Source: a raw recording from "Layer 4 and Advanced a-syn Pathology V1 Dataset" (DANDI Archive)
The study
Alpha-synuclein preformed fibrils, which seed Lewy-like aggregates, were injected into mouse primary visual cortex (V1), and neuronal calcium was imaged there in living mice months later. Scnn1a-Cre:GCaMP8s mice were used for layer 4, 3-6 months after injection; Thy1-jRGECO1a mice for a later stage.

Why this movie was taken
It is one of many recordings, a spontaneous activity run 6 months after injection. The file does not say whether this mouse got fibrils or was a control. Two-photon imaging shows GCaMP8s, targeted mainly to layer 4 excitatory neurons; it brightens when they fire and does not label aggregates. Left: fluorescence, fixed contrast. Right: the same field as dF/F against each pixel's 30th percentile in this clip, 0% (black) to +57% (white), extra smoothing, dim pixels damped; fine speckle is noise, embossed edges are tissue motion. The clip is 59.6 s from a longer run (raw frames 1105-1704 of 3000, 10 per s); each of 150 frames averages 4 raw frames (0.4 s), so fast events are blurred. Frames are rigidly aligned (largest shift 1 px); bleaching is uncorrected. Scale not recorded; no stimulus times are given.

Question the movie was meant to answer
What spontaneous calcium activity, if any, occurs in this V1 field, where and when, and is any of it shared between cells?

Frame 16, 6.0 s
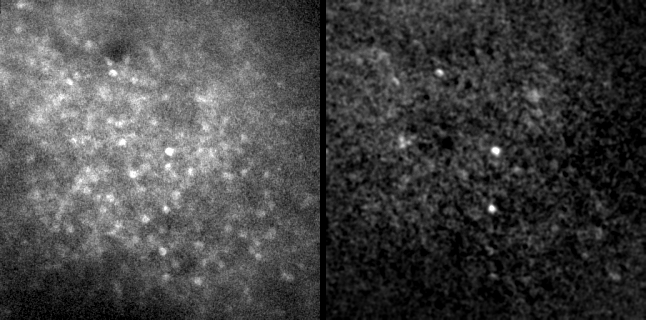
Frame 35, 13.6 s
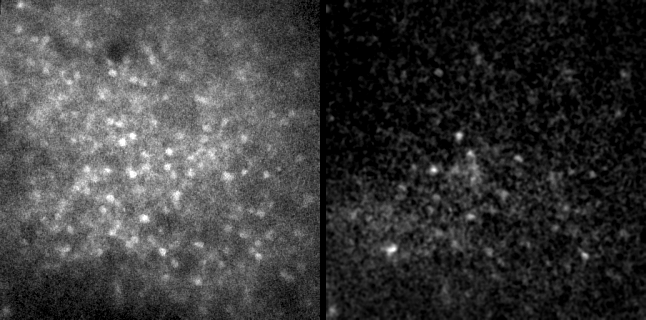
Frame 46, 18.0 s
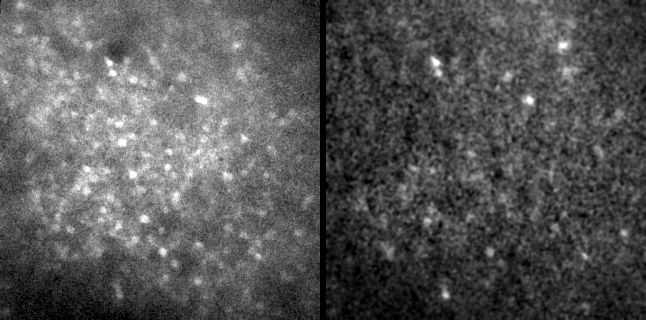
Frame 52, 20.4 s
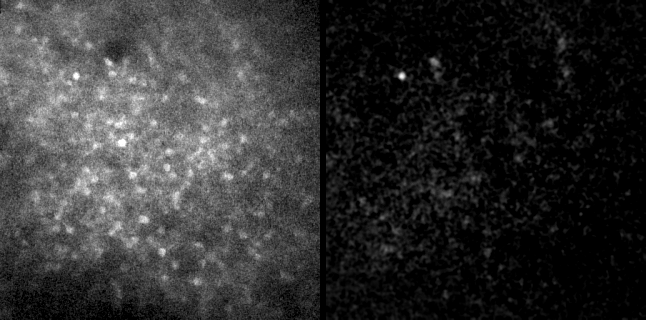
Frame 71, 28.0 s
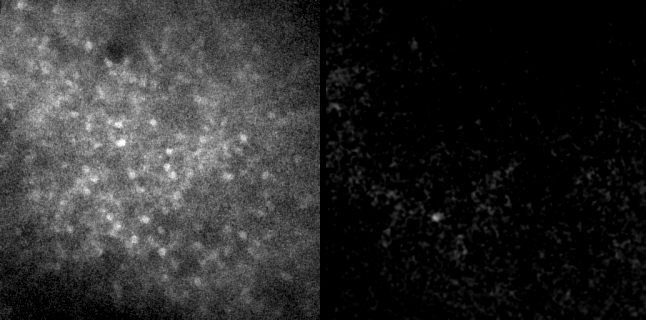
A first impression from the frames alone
Some inactive somata appear as dark holes within the shared rises. Seen: in the close-ups at 6.0, 8.4 and 11.6 s, a compact soma-sized hole sits where the conspicuous soma later fires. Its dF/F stays near zero while the tissue around it rises. A second hole appears just above it at 8.4 s. At 33.2 s a hole lies close to the site of the vessel-side neuron that fired strongly at 8-10 s. Why it matters: a purely multiplicative change in laser power or detector gain should raise a bright soma by the same percentage as its surroundings. Holes are therefore evidence that part of the rise is real neuropil signal, against the summary's remark that structural contrast scales almost with the field. Inference: these cells may be excluded from, or suppressed during, the shared drive. Main caveat: a long-active soma has a higher 30th-percentile baseline, which alone could push it down by some percent.

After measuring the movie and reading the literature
Bright quiet cells look dark during background rises
When the background glow of the visual cortex rises, bright nerve cells that are not firing look like dark holes in a percentage map, probably because their own steady light makes the same kind of rise a smaller percentage; nothing shows that they are switched off.

What could not be tested comes first. The reader asked for all 3,000 frames with separate gain and additive terms; only 150 averaged frames per movie were available, so the two terms were not separated. Axial motion, blood flow and injection identity are unknown.

The holes are real features of the dF/F display. The bright soma left of centre is at 0-6% while its surround is 9-21% up, and later fires. The soma above it is a hole at frame 22. The vessel-side site at frame 84 is weak. Most deep dips fall on cells, 14 of 20, but only 21 of 120 cells are clear holes in the mean map and 35 are the opposite.

A baseline raised by activity contributes, by about 6% for the bright soma (inference), but silent-period slopes of 0.57, 0.69 and 0.55 remain below one. In the six movies, 410 of 526 usable somata rise by a smaller fraction than 95% of somata in a pure gain simulation. The weakest movie hardly separates cells from background (p 0.04).

This supports the reader's first inference in a narrower form: a pure gain change at the stated dark level does not fit. It is not independent of the dark level, and a gain-like part is likely, because median soma slopes lie between addition and gain in every movie.

The second inference, exclusion or suppression, is not supported. Only 66 of 526 somata rise less than their surround in absolute counts, and the vessel-side soma's fast slope is at least 1.03, although its slow, unfiltered rise was smaller. The same numbers count against my own simplest reading: neuropil spill-over, measured at 0.73 in a vessel, is too small to be all of the light that moves in a soma. What remains is dilution by steady light, with the source of the moving part untested.

Could processing make it? The per-pixel percentile baseline can deepen a hole and clipping at 0% blackens it, but neither explains the slopes. Four-frame averaging and smoothing mix soma with surround and should shrink holes (inference); the gain simulation shared the frames, contrast ceiling and cell selection and did not reproduce them. Choosing one minute of a longer run fixes which cells look silent. Lateral motion does not track the field.

The nearest paper opened reports coherent neuropil modulation in mouse V1, weaker coupling of somata, and vessel spill-over near 0.6; decontamination methods address the same problem. Only the layer 4 setting is new. The practical lesson is to correct for neuropil before reading silence or synchrony from these maps.

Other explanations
1. Baseline alone (about 7%). For: a shift of about 6% for S1. Against: silent-epoch slopes, insensitive to baseline offset, stay at 0.49-0.69.
2. Pure gain (about 8%). Against: 410/526 somata fall below the gain simulation's 5th percentile; regional traces have 88.5% in one component against 99.5% for gain, though local activity on top of gain could do that. For: this depends on the dark level. With dark set to zero, 302 of 526 somata (69/103, 56/102, 43/84, 72/104, 39/68, 23/65) are below the gain line, little more than the half that noise would give, so no gain-free claim independent of the dark level is made. The caption's dark is 187, and background pixels gave 229, which favours the case against gain. A partial gain component is likely.
3. Exclusion or suppression during the shared drive (about 5%). For: the unfiltered V rise of 58 against 78 counts. Against: V's fast slope is at least 1.03; 460 of 526 somata have absolute slopes of 1 or more.
4. Motion or blood flow (about 10%). Lateral motion: residual shifts at most 0.71 px, correlation with the field at most 0.13 in size, and the result holds in the stiller half of frames (main 91/106 below 1, median 0.89). Sharpness falls slightly as the field rises (r to -0.32 in two movies), which fits haze or defocus. Axial motion and haemodynamics could not be measured.
5. Other mixtures, about 5%.

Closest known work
Nearest, PMC5519560 (opened, passages): mouse V1 layer 2/3. Same: field-wide coherent neuropil modulation, somata less coupled to it, spill-over gauged from vessel lumens (typical 0.6; here 0.73). Different: OGB and GCaMP6s, gratings, no fibrils; dark holes not mentioned in the passages read. Left as new: only that the same effect appears in layer 4 GCaMP8s spontaneous runs of this dataset.
PMC5823956, FISSA (opened, passages): out-of-focus neuropil contaminates soma signals, most critical when neuropil is modulated; weight 0.7 in vivo. A method paper.
PMC8643497 (opened, passages): alpha-synuclein fibrils, layer 2/3 somatosensory cortex, neuropil-corrected, more spontaneous activity and synchrony; no silent-cell holes in the passages read.
PMC9950142 (abstract only): neuropil signal follows the local field potential. PMC6338468 (abstract only): neuropil engulfing striatal somata.

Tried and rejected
Left-panel trace of S1: rejected, core at the display ceiling. Counting somata with slope below 1: too lenient, since gain simulations give 64/113 to 61/75; replaced by the 5th percentile. Slopes too small for gain at any dark level: not decisive, see rivals. Brightness dependence as proof of addition: clear in three movies, absent or near zero in three. Passive spill-over as the whole account of V: dropped after its fast slope proved at least 1.03. Not run because the data are not supplied: all 3,000 raw frames, z-stacks, blood-flow channel, injection identity.

